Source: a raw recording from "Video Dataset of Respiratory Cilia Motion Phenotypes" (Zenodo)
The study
The authors built a collection of high-speed videos of mouse trachea under different temperatures, drugs and ACE2 manipulation, with masks of the ciliated area and beat-frequency values, as a benchmark for computer analysis of ciliary beating. Only the 14 control movies are in this archive.

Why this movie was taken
It is one of several control fields, not chosen for any event. It shows a live, unlabelled tracheal explant from a BALB/c mouse (6-10 weeks by the general methods), kept in L-15 with 10% FBS and imaged within 2 days at 22 C. The ciliated edge is seen from the side. Grey is transmitted light (DIC, 40x with extra 2.5x), a single focal plane. 125 frames, 8 ms apart, 0 to 0.992 s; 0.0998 µm per pixel, 64 µm wide. Each frame averages two raw frames taken at a stated 250 frames/s, so very fast motion is blurred. Camera stripes were subtracted; there is no registration. No stimulus is recorded during the clip, and the larynx direction is unknown. Small motionless dark specks are probably dust in the optics, and faint lines camera pattern (both inferred).

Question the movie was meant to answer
What motion, if any, is visible along the tissue edge in an untreated sample at room temperature, where is it, and how fast and how regular is it?

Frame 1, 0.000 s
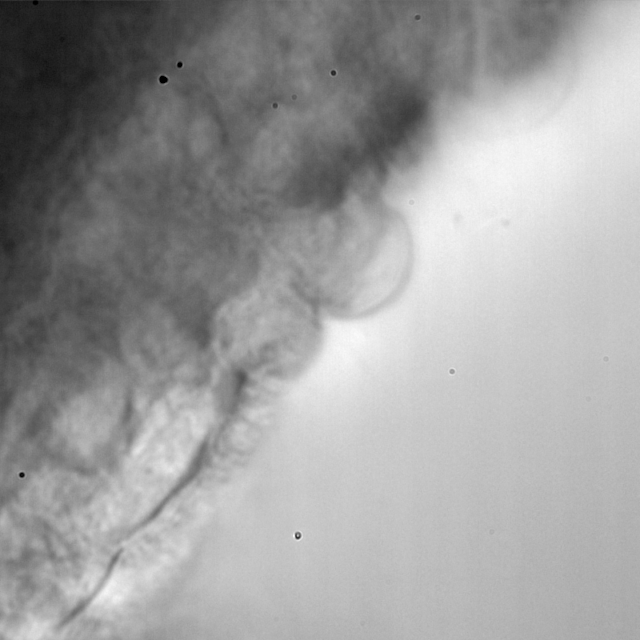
This is the airway lining of a mouse trachea in profile, a sheet that in life moves mucus along the airway. Multiciliated cells each carry many motile cilia, beside secretory cells, with basal cells beneath. In each cilium, axonemal dynein motors burn ATP to slide microtubule doublets, bending the shaft in a fast power stroke and a slower recovery stroke; neighbours normally beat slightly out of phase, making metachronal waves. Other work shows that beating slows with cooling, so this control clip tests the baseline rate and regularity at 22 C, without drug or stimulus.

The epithelium keeps a ciliated stretch along its lower flank: the apical border shows as a thin dark line, and beyond it a finely streaked fringe reaches about 5-6 µm into the medium, the expected length for mouse tracheal cilia. Further up the edge, two smooth domes about 10 µm across protrude into the lumen. The outer one has a clear, thin-rimmed cap without obvious cilia, so it is probably a swollen or blebbing cell, perhaps a bulging secretory cell or one being shed after dissection. The other adjoins the fringe. Thick tissue behind hides deeper cell layers. One frame cannot show whether the cilia beat; the fringe is where to look.

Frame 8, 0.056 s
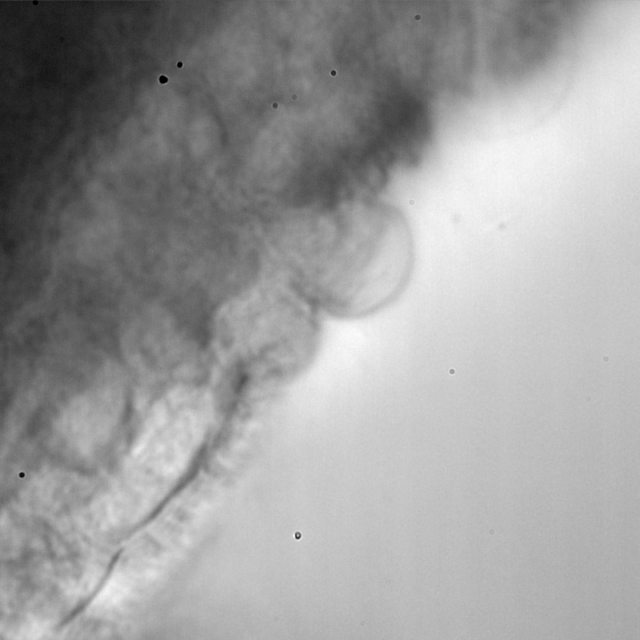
The cilia are beating. Within 56 ms the fringe below the inner dome changes shape while the apical border beneath it stays put, so the shafts are bending actively rather than the tissue drifting. The shafts start curled, lie over and crowd closer to the cell surface by about 16-32 ms, stand out again as distinct, roughly parallel streaks by 40-48 ms, and blur once more by 56 ms. The opening posture has not come back, so this may be only part of a beat; I cannot yet assign power and recovery strokes or give a frequency. Neighbouring tufts share similar angles, suggesting local coordination, perhaps through the fluid they share.

A second active patch probably lies above the outer dome, where the dark tissue margin sprouts short finger-like projections that change between frames. Both domes hold still as the cilia work. One faint speck in the lumen also moves by roughly half a micrometre, too little to separate ciliary flow from Brownian motion.

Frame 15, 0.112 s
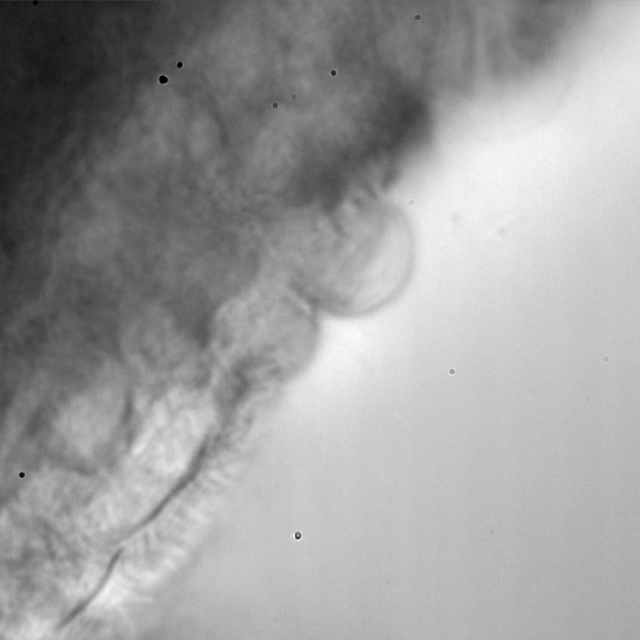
The cilia keep beating, but not all in step: cells along the fringe reach similar postures at different times. Nearer the inner dome, the shafts separate into distinct streaks by about 72-80 ms. Some 10 µm further down the border, the row becomes clearest only at 96-112 ms, as evenly spaced, gently curved shafts. A phase lag of this kind fits metachronal coordination, in which each cilium's beat is biased by the flow its neighbours make, though one pass could also reflect cells with independent timing. Cilia can also look clearer simply because they are moving slowly, so I still cannot name power and recovery strokes or settle a frequency.

The second patch now looks more securely ciliary: its finger-like projections bend and change spacing over the outer dome's upper margin. Fine streaks also shift across the inner dome's base, so that cell may be ciliated or merely overlapped by its neighbours' cilia. Both domes and the apical border hold their positions, so the epithelium stays anchored as the cilia work.

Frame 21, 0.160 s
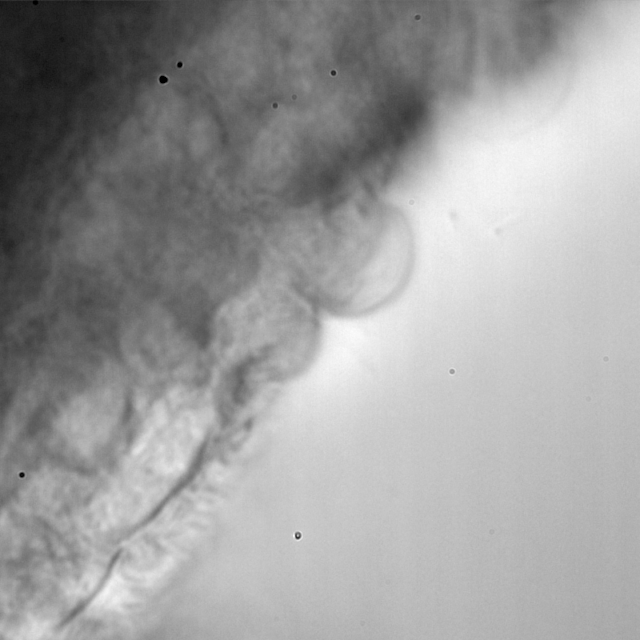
The cilia nearest the inner dome fold into a curled posture and stay there, so this beat has a slow phase. From about 0.112 s their tips gather into a hooked, dark-tipped tuft close to the apical border, and the same tuft is still there at 0.160 s. The clear postures at 0.040-0.048 and 0.072-0.080 s were other phases, so no cycle has yet come round again and I cannot give a frequency. Single mouse tracheal cilia likewise alternate a fast effective stroke with slower phases (PMC6197291). Partway down the border, shafts change faster over the same interval, so the two stretches are at different phases.

At the inner dome's base, the streaks gather into a longer, darker band, probably cilia bunching or overlapping, though their parent cell remains uncertain. The dark body among the shafts just below sits at the tip of the curled tuft and is probably overlapping ciliary tips, though trapped mucus is possible. Above the outer dome, the projections keep bending and changing spacing. Two lumen specks shift only about 0.3 µm, so steady transport remains unproven.

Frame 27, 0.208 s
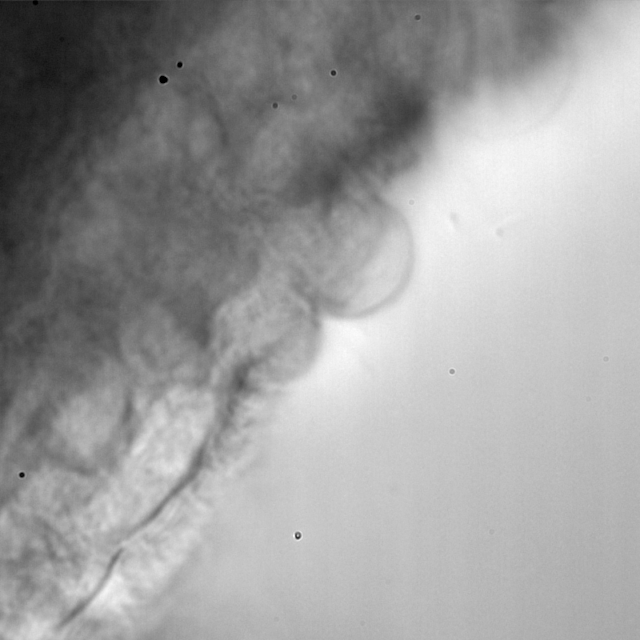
The cilia nearest the inner dome leave their curled posture and open. The hooked, dark-tipped tuft, held since about 0.112 s, loosens from 0.184 s and becomes a set of fine parallel shafts by about 0.192-0.208 s. Curling therefore lasted some 70 ms. None of the postures at the start of the clip has come back yet, so a full cycle here takes more than 200 ms and these cilia beat more slowly than about 5 Hz. Partway down the border, the shafts stand as separate, evenly spaced streaks at about 0.168-0.176 s, then soften by 0.208 s. The two stretches again reach clear postures at different times, which supports a phase lag but does not yet show a travelling wave.

The dark body I suggested might be mucus disperses as the tuft opens, so it was more likely overlapping cilia. The dark band at the dome's base also gathers toward its upper end, consistent with cilia unbunching. The apical border stays anchored, and the lumen specks still show no clear transport.

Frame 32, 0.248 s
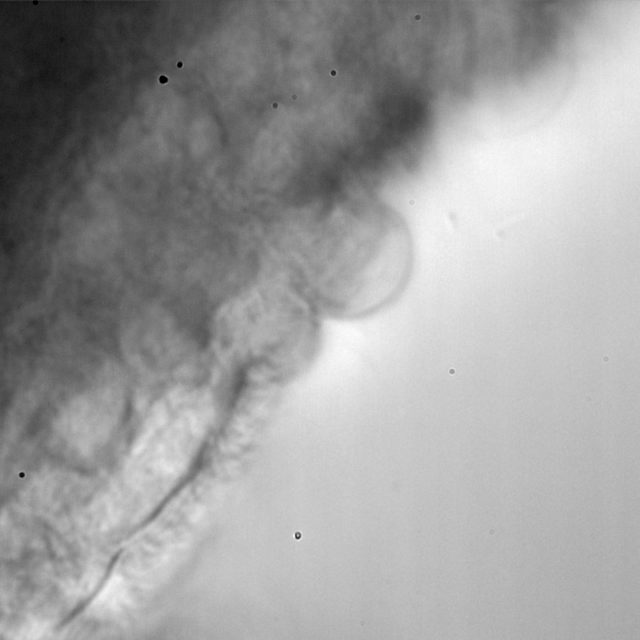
The cilia keep changing posture without yet returning to an earlier one, so the beat is slow. Nearest the inner dome, the shafts are crowded and soft at 0.208 s, lean and curl through 0.216-0.224 s, then separate into a row of hooked, nearly parallel shafts by 0.232-0.248 s. This row differs from the bunched, dark-tipped tuft of about 90 ms earlier, so clear shafts occur in more than one phase of the beat, and the interval between clear views cannot be read as the period. The similar curvature of neighbouring shafts still points to local coordination.

At the inner dome's base, the dark patch becomes a smooth, narrow band running toward the apical border. It lacks the curled tuft that lay beside it at 0.160 s, so the cilia there are in a different state, though which cell bears them remains unclear. The projections above the outer dome blur by 0.248 s. The apical border and both domes stay anchored, and the lumen specks show no clear transport.

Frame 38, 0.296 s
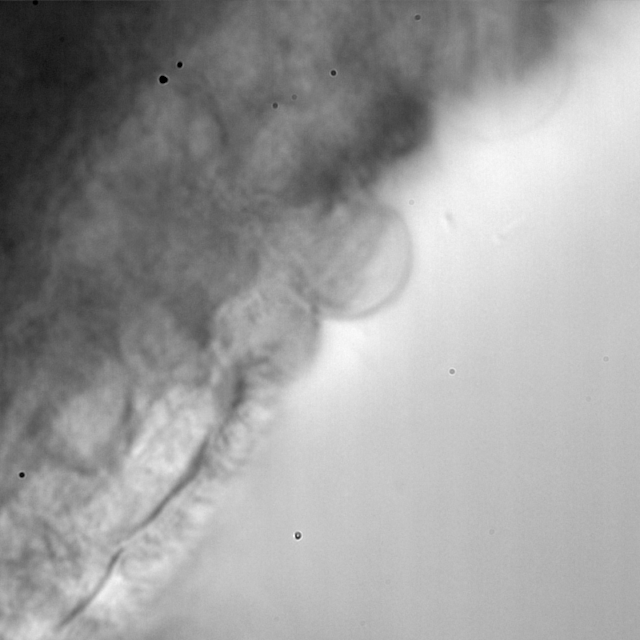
The cilia nearest the inner dome come back to the posture in which the clip began, giving the first full cycle. Hooked shafts straighten into fine parallel streaks by 0.256 s, sweep quickly toward the dome at about 0.264-0.272 s, then curl into a looped, finely streaked tuft by 0.288-0.296 s, much like the tuft at 0.000-0.016 s. A cycle of about 0.29 s means roughly 3.5 Hz, slow for airway cilia. In other mouse tracheas at 22-24 C the mean was 12.6 Hz (PMC4199259), so I hold this lightly after one repeat. Partway down the border, shafts that were soft or looped separate into an evenly spaced row only by 0.296 s, so the two stretches are still out of step.

The dark band at the inner dome's base shortens to a compact patch by 0.280-0.296 s. Above the outer dome, projections sharpen around 0.264-0.272 s and blur again by 0.296 s. Two lumen specks shift about 0.4 µm, still too little to establish flow.

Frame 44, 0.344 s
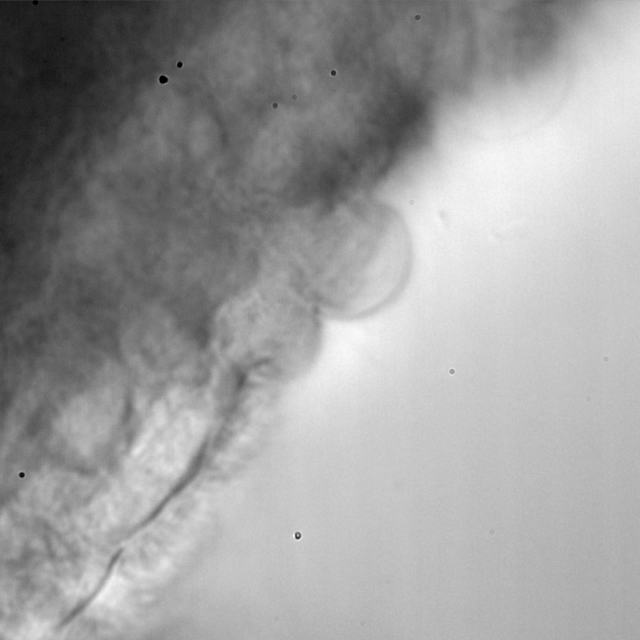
The cilia make a quick sweep, and the slow rhythm gains support. Nearest the inner dome, the tuft arches over by 0.304-0.312 s, reaches out into the medium as distinct shafts by about 0.320-0.328 s, swings toward the dome, and leans into fine, soft streaks by 0.344 s. A similar extension and sweep came at about 0.072-0.080 s, some 260 ms earlier, which gives about 3.8 Hz, close to the 0.29 s repeat. Partway down the border, the shafts also swing toward the dome near 0.344 s; their last quick swing was near 0.136 s, so that stretch may cycle somewhat faster, in about 0.21 s. The two stretches sweep together this time, so their phase lag is not fixed.

At the inner dome's base, the dark patch draws out briefly, with a hooked streak reaching across the dome. The apical border stays anchored. A lumen speck shifts about 0.6 µm toward the tissue, not enough to establish sustained flow.

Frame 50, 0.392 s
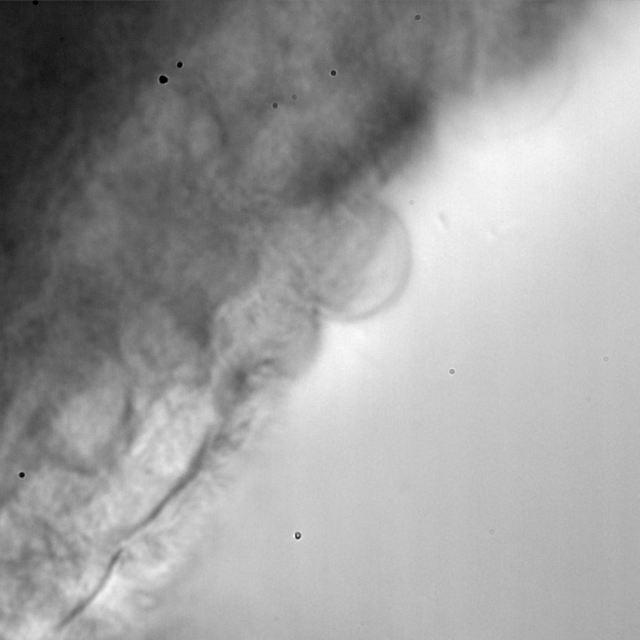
The cilia nearest the inner dome fold back after their sweep and begin the slow, curled phase again. Soft, leaning shafts separate into fine streaks by about 0.368-0.376 s, then gather into a darker, bunched tuft against the apical border by 0.384-0.392 s. The same tuft began to form at about 0.112 s, so roughly 280 ms separates the two, again close to 3.5 Hz. Each of three phases, the opening loop, the quick sweep and now the curling, has returned after about 260-290 ms, so this is probably the true beat period.

At the inner dome's base, the dark band has shortened to a compact patch since about 0.360 s, with a small curled loop beside it on the dome. Its cilia probably follow the same slow cycle, because it too was darkening and gathering near 0.112-0.136 s.

The apical border and domes stay anchored. Two lumen specks shift only about 0.1-0.5 µm, giving no evidence of steady flow.

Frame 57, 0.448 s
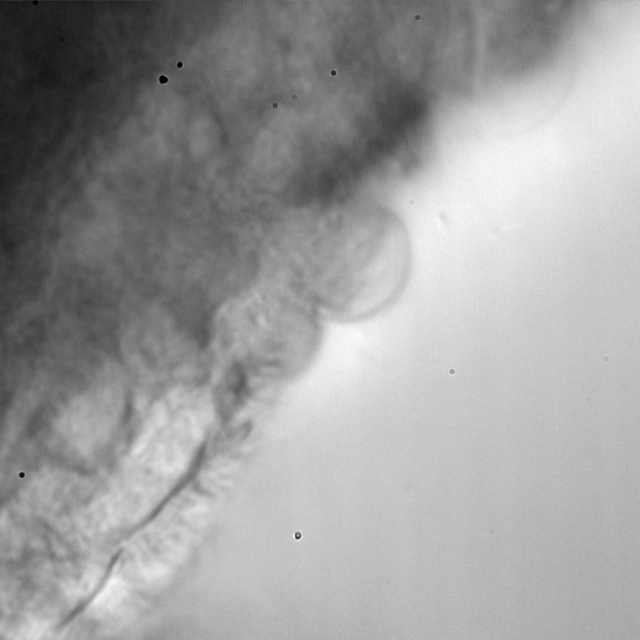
The cilia nearest the inner dome hold their curled posture, repeating the previous cycle. The bunched tuft loosens slightly at about 0.408 s, then keeps a hooked, dark-tipped outline through 0.432-0.448 s. The same outline stood in the same place at about 0.144-0.176 s, so the cycle has come round in about 0.29 s, or roughly 3.5 Hz. Both times the tuft stays curled for many tens of milliseconds, so the slow phase is part of each beat, not a pause in one of them. Dynein-driven bending here is slow but recurrent.

At the inner dome's base, the dark patch is again broad and dark beside the curled tuft, as it was then, so its cilia probably keep the same period.

Just below the looped tuft, neighbouring shafts separate into short, parallel streaks by 0.448 s, so posture changes within a few micrometres, probably a local phase difference. Above the outer dome, projections re-emerge by 0.432-0.448 s. The epithelium stays anchored, and the lumen specks still show no sustained transport.

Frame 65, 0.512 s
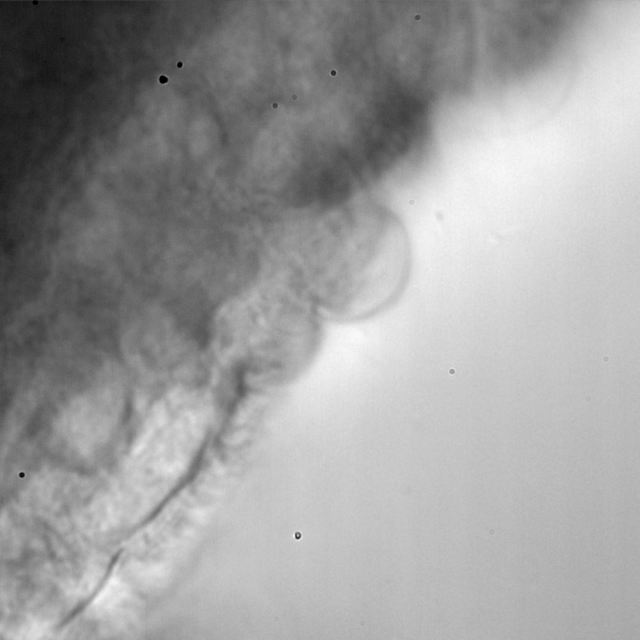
The cilia nearest the inner dome leave their curled posture and unfold. Their looped tuft, gathered since about 0.384-0.392 s, is still recognisable at 0.480 s, then breaks into streaks by 0.488 s and becomes a row of fine, curved, nearly parallel shafts by 0.504-0.512 s. About 90 ms spent curled is near a third of a 0.29 s cycle, so the beat is uneven, with a slow phase followed by quicker movement. The tuft opened in the same way at about 0.184-0.208 s, some 300 ms earlier. Single mouse tracheal cilia also slow down between their fast effective stroke and their recovery stroke (PMC6197291), so slow phases need not mean failing cilia.

At the inner dome's base, the dark patch lengthens from about 0.480 s into a narrow band running toward the apical border, as it did near 0.192 s when the tuft last opened.

Further down the border, shafts show clearest at about 0.504 s. The epithelium stays anchored, and lumen specks move only about 0.4-0.5 µm.

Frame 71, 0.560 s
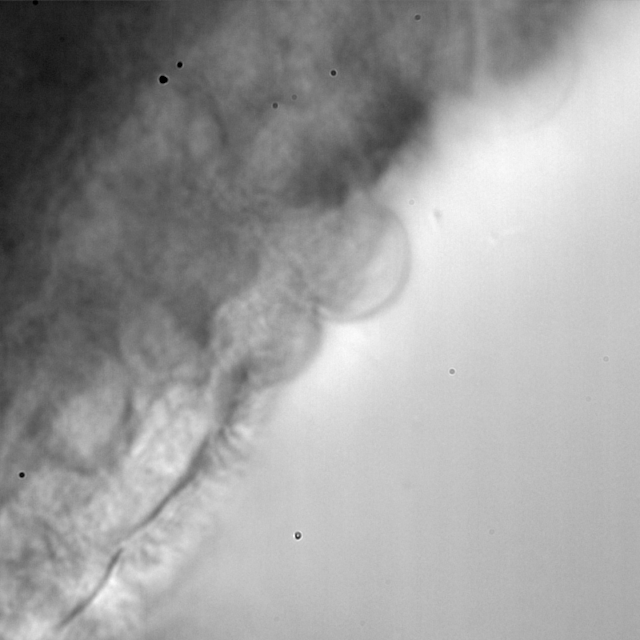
The cilia nearest the inner dome keep unfolding toward their next sweep. The shafts hook over at 0.520-0.528 s, form a streaked loop at 0.536 s, then separate by 0.544 s and splay outward from the apical border by 0.560 s. A similar splayed set of shafts appeared at about 0.256-0.272 s, some 290 ms earlier, so the order of postures, curled, opening, splayed, is being kept from one cycle to the next. That regular order argues against tufts merely drifting in and out of focus.

At the inner dome's base, the dark patch draws out into a long, continuous band around 0.536-0.552 s, then turns broad and diffuse by 0.560 s. It has stayed long for several tens of milliseconds after being compact between about 0.360 and 0.456 s, which fits the same slow cycle.

Further down the border, the row is clearest at about 0.528 s, while the upper tuft is still looped, so local phases differ. The epithelium stays anchored, and lumen specks show no sustained flow.

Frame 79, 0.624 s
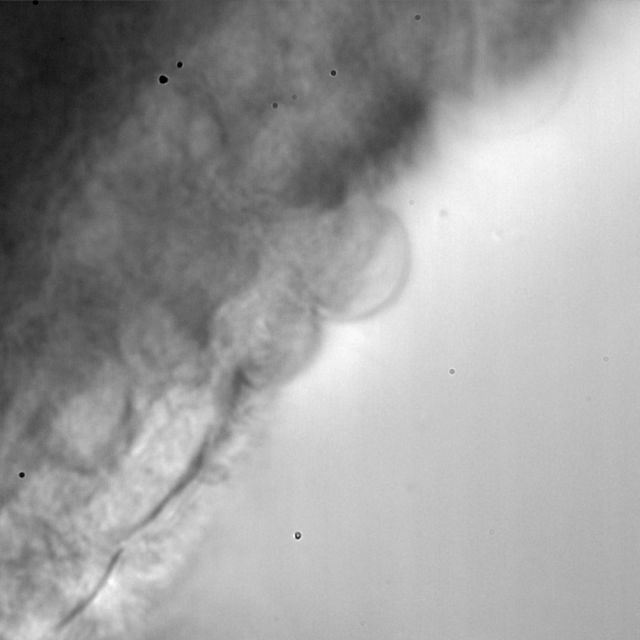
The cilia nearest the inner dome make their quickest sweep yet, and its form suggests the effective stroke. A small group of shafts a few micrometres below the dome arches over at about 0.584 s and reaches some 5 µm out at 0.592-0.600 s. Its tips travel toward the dome at roughly 140 µm/s, far from the cell surface, and a tuft is hooked close to the apical border again by 0.616-0.624 s. Earlier sweeps near 0.072 and 0.336 s went the same way, whereas near the surface the shafts mostly drift slowly away from the dome, at about 5-35 µm/s. In single mouse tracheal cilia the effective stroke is the faster one and its tip travels higher (PMC6197291), so the effective stroke here probably points toward the inner dome. The sweeps are about 264 ms apart, near 3.8 Hz.

At the inner dome's base, a hooked streak reaches across the dome by 0.616-0.624 s. Projections above the outer dome sharpen from about 0.592 s. The epithelium stays anchored, and lumen specks shift about 0.3-0.6 µm.

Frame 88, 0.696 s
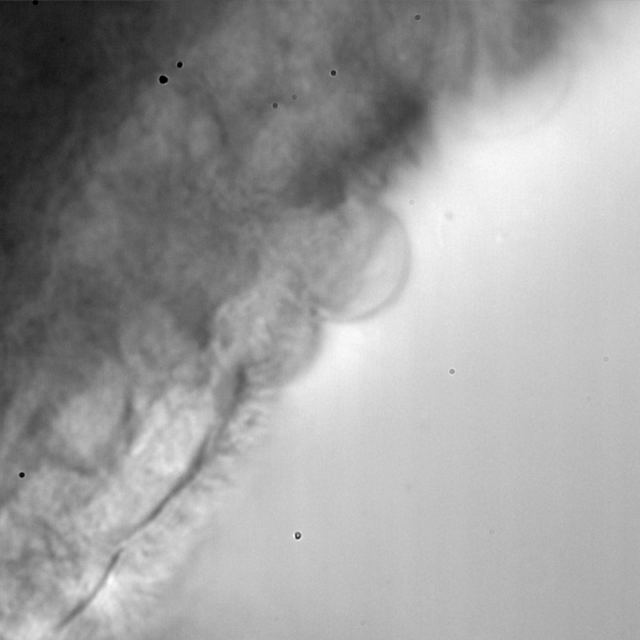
The cilia a few micrometres below the inner dome unfold from their hook and settle toward the curled phase again. The tuft hooked close to the apical border at 0.624 s opens into separate, outward-pointing shafts by 0.640 s, which become shorter and more comb-like around 0.656-0.672 s. By 0.680-0.696 s a dark-tipped, curled tuft stands just under the dome again, as at about 0.144-0.176 and 0.408-0.448 s. That is again roughly 270-290 ms, though the tuft is smaller this time, so the timing recurs better than the exact shape. Between the sweep and this tuft, features near the surface drift away from the dome, the direction expected of the recovery stroke if the quick sweep was the effective one.

The hooked streak at the inner dome's base is gone by 0.640 s, and the dark patch there remains a band, perhaps because overlapping cilia are out of step. The epithelium stays anchored. Two lumen specks near the outer dome shift about 0.4-0.6 µm away from the tissue, so sustained flow remains unproven.

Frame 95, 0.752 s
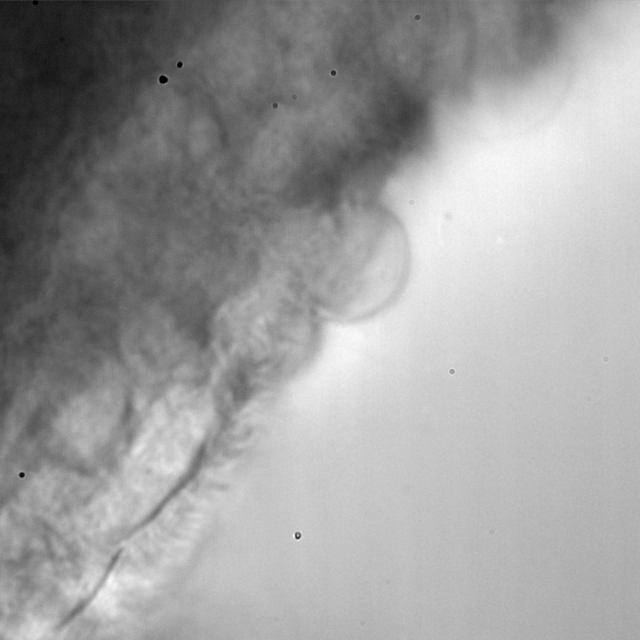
The cilia above the outer dome sweep back from the lumen, the clearest stroke yet in this second patch. At 0.696-0.720 s they project past the tissue margin as fine fingers; by 0.736-0.752 s that margin is smoother and short streaks lie over the dome's upper edge. The cilia therefore probably folded back or swung out of focus within about 16-32 ms, a pace similar to the main fringe.

At the inner dome's base, the dark band stays long and narrow until about 0.704 s, then becomes a broad, diffuse patch by 0.744-0.752 s. Just below, the dark-tipped tuft distinct at 0.696 s softens by 0.736 s and re-forms as curved, nearly parallel hooks by 0.752 s. This posture resembles the one at about 0.464-0.472 s, so the cycle of roughly 0.29 s continues near the dome, and neighbouring cilia still bend together locally.

The epithelium stays anchored, and lumen specks shift only about 0.5 µm or less.

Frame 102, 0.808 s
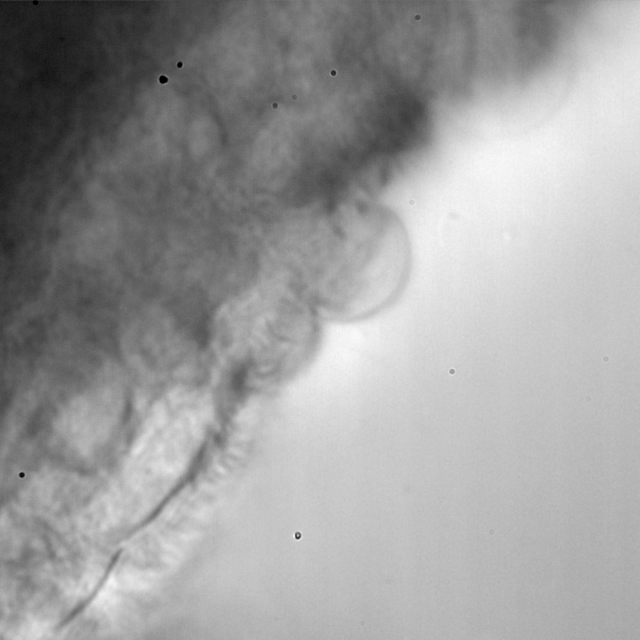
The cilia above the outer dome return toward the lumen. The margin, smooth at 0.752 s, carries short fingers over the dome's upper edge again by about 0.776-0.808 s. Fingers also stood there at 0.696-0.720 s, but they can show on both the outward and the return bend. The margin as a whole has been darkest near 0.216, 0.424 and 0.648 s, so this patch cycles about every 0.21-0.22 s, near 4.6 Hz, a little faster than the cilia beside the inner dome.

Below the inner dome, the hooked shafts form a comb-like row of curved streaks by 0.784-0.800 s, as at 0.504-0.512 s one cycle earlier, then lie as short, fine streaks by 0.808 s. Further down the border, shafts swing quickly toward the dome near 0.81 s, about 0.22 s after their last swing at 0.592-0.600 s. The dark patch at the dome's base is compact.

Two lumen specks near the outer dome move about 0.4-0.7 µm away from the tissue together. Shared motion suggests fluid pushed by the cilia more than Brownian jitter, but it may be only a back-and-forth surge.

